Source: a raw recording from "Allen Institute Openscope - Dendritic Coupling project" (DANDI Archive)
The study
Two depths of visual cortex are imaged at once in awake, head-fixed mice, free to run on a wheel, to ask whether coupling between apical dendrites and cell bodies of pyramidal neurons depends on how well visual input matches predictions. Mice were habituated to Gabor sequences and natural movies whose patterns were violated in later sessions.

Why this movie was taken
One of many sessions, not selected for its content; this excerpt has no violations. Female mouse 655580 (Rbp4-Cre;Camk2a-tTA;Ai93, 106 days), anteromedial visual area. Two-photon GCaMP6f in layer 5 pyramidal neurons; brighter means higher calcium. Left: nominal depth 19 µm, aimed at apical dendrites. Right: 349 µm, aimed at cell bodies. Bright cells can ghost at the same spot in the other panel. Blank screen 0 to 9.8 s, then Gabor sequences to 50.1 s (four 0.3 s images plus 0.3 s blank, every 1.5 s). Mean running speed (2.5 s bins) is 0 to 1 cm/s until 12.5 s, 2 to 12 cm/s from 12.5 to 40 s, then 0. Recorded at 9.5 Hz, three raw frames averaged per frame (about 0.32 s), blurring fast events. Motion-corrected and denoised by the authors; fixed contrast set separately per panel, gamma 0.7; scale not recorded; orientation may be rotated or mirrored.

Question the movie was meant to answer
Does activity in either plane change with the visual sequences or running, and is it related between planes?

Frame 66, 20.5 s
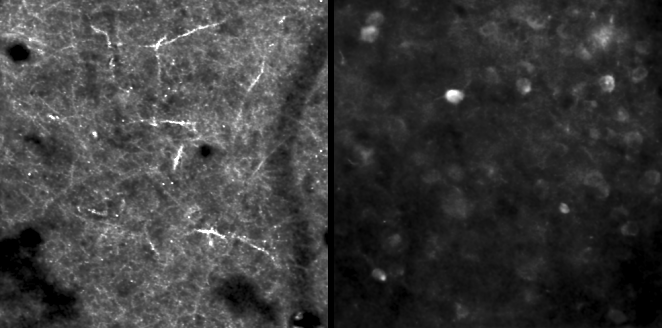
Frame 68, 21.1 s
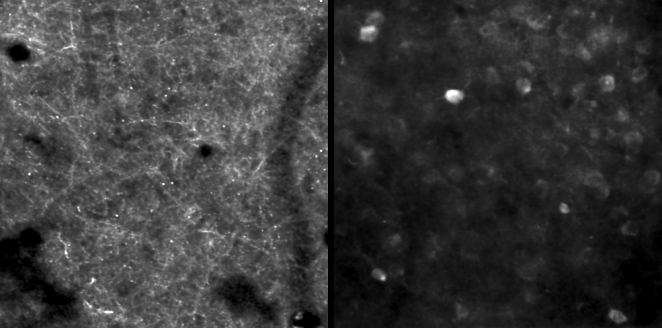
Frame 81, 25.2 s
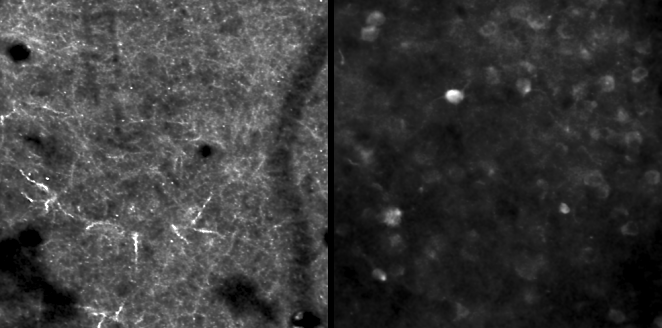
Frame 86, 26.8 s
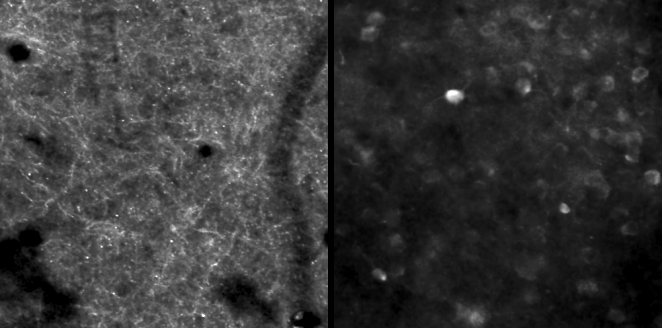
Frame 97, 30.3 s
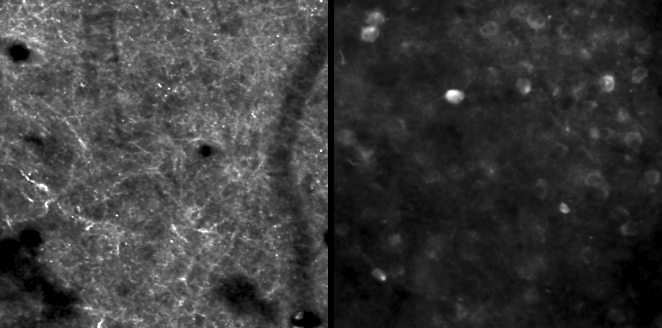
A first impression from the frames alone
The 20.5 s tuft event separates into two units that later fire alone, and its apparent branch point looks like two crossing dendrites. Seen: at 20.5 s a forked branch, a horizontal branch, a thick segment by the small vessel, a lower branch and an oblique segment by the large vessel blaze together, with two deep patches. At 24.3 s the short piece and descending stem of the fork, the horizontal branch, the thick segment and the lower branch return with only the compact deep patch, while the long oblique arm and the large-vessel segment stay dark. At 47.0 s the reverse occurs: the long oblique arm and the large-vessel segment return with the edge patch, while the stem, horizontal branch and thick segment stay dark. Inference: this double separation, with a different deep patch for each half, favours two layer 5 neurons whose dendrites cross at the 'fork' and which were co-active at 20.5 s. It corrects the notes' single-tuft reading and warns that shared onset and decay do not define one tuft. One neuron with independently active tuft branches remains possible.

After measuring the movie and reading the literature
One flash, two neurons: a false dendrite fork
Dendrites that flashed together as if they were one branching tree also flashed in two separate sets, each with its own deep spot, so the apparent fork is most likely two neurons' dendrites crossing in the image, although no depth scan exists to prove it.

The test that would decide this, a z-stack through the fork, does not exist here, and 50 s gives few events: two of set A, four of set B, one of them shared. This is one fork in one field.

At 20.5 s much of the superficial plane lights up at once, including what looks like a forking dendrite. Read as one tree, it would be a single tuft event. The pixels say otherwise. Set A (stem and short piece, horizontal branch, thick segment, lower branches) fires again at 24.3 s in 8 of 8 segments, while 0 of 4 set B segments do. Set B (the arm and the large-vessel segments) fires again at 47.0 s in 4 of 4, and at 13.9 and 21.7 s in 3 of 4, with 0 of 8 A segments. Without the shared event, correlation between the sets is 0.07 and within each set 0.84. Focus loss cannot explain it, since B fires alone on both sides of A's solo event; motion was negligible.

Each solo pattern runs through the apparent fork as its own line, and B crosses A again further left. Abutting arms of a real branch point should not separate so cleanly (inference).

A compact deep patch fires in 2 of 2 A events and an edge patch in 4 of 4 B events, but 2 of the edge patch's 6 events lack B. Failure to reach the tuft would explain that (PMC6974354); a wrong pairing would too. That the patches are parent cells is untested.

Four days later pattern A matched three times, with the same deep patch (r = 0.83) and a silent edge patch. The arm and stem were not visible there, and a third recording showed neither unit, so the crossing has no replicate.

Against the reading: the control unit mostly fires as a whole, yet one of its events was partial, with one of six segments silent. Amplitude ratios within B vary. A quarter of the 20.5 s pixels belong to neither solo pattern, and some A segments overlap other processes.

Their meeting at 20.5 s needs no cause: chance gives 0.14 to 0.18, and frame averaging merges events up to 0.3 s apart. B in fact led slightly.

I put two crossing neurons at 92%. The caution itself is printed: sub-resolution crossings are common (PMC10244179), segments often intersect (PMC10192216), and tufts can be erroneously merged (PMC11677229). What remains new is one worked example.

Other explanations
1. One neuron with independently firing tuft halves (about 0.06). For: local tuft events exist (PMC10244179), and the control unit's partial f120 event. Against: in V1 layer 5 sibling branches correlate at about 0.92 and branch-specific events are about 3%, limited to the smallest amplitudes (PMC6974354); here solo events are large (A 0.79-0.95 of maximum at f78); the deep patches differ; four abutting arms pair into two through-lines.

2. Focus or tissue shift after running stopped hides A at 47 s (about 0.01). For: a dark vessel-like band differs at f150, and the left part of the arm is relatively brighter there. Against: 0 of 8 A segments fire at f45 and f70, before the stop.

3. Interplane crosstalk (under 0.01): deep patches do not sit under the superficial branches.

4. More than two neurons (about 0.2, compatible with the main reading): about a quarter of f66 pixels are unexplained, and amplitude ratios within B vary.

Data handling: projection through the optical section is the proposed cause of the false fork. Three-frame averaging could turn events up to about 0.3 s apart into one 'joint' flash, but cannot produce the solo events. Denoising could smear or suppress weak signal, but not remove all 8 A segments while B stays bright. The 50 s excerpt limits the event count and could hide further joint events.

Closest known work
Nearest: PMC6974354 (opened, passages). V1 layer 5 tufts, sparse label; branches of one neuron correlate at 0.96 in its example while a branch of another neuron in the same field correlates at 0.13. Branch-specific events are rare; about 40% of somatic events fail to reach the tuft. Same logic. Differs: sparse, traced branches.

PMC10244179 (opened, passages): assigned dendrites to somata using correlation thresholds and warns that even slight expression density 'commonly leads to crossings of neuronal processes at distances smaller than the imaging resolution'. Same caution; V1, semi-sparse.

PMC11677229 (opened, passages): says two-photon segmentation may have 'erroneously merged multiple tufts' and tested it with volumetric SCAPE. Same caveat; barrel cortex.

PMC10192216 (opened, passages): segments often intersect; its test targets over-splitting rather than false merging.

PMC10860604 (opened, passages): V1 predecessor; no crossing example in the passages read.

PMC13537764 and PMC5661356: listed by searches, not opened.

Left as new: only this one worked example in AM in a densely labelled line, with a deep correlate for each set.

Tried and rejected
Residual motion (at most 0.05 px at the events) and duplicate frames: negligible. Focus change: rejected because B-only events flank the A events. Loose per-segment traces in other sessions were contaminated by neighbouring dendrites, so whole-pattern matching with flipped nulls was used. 'Shared onset and decay' at f66 is only approximately right. A second deep patch at (200,23) fires only at f150, so it is not B's consistent partner. Circular-shift p for A vs B is not relied on: with so few events any coincidence looks extreme. The within-tuft control was only partly clean (f120), so the probability was lowered from 0.94 to 0.92.

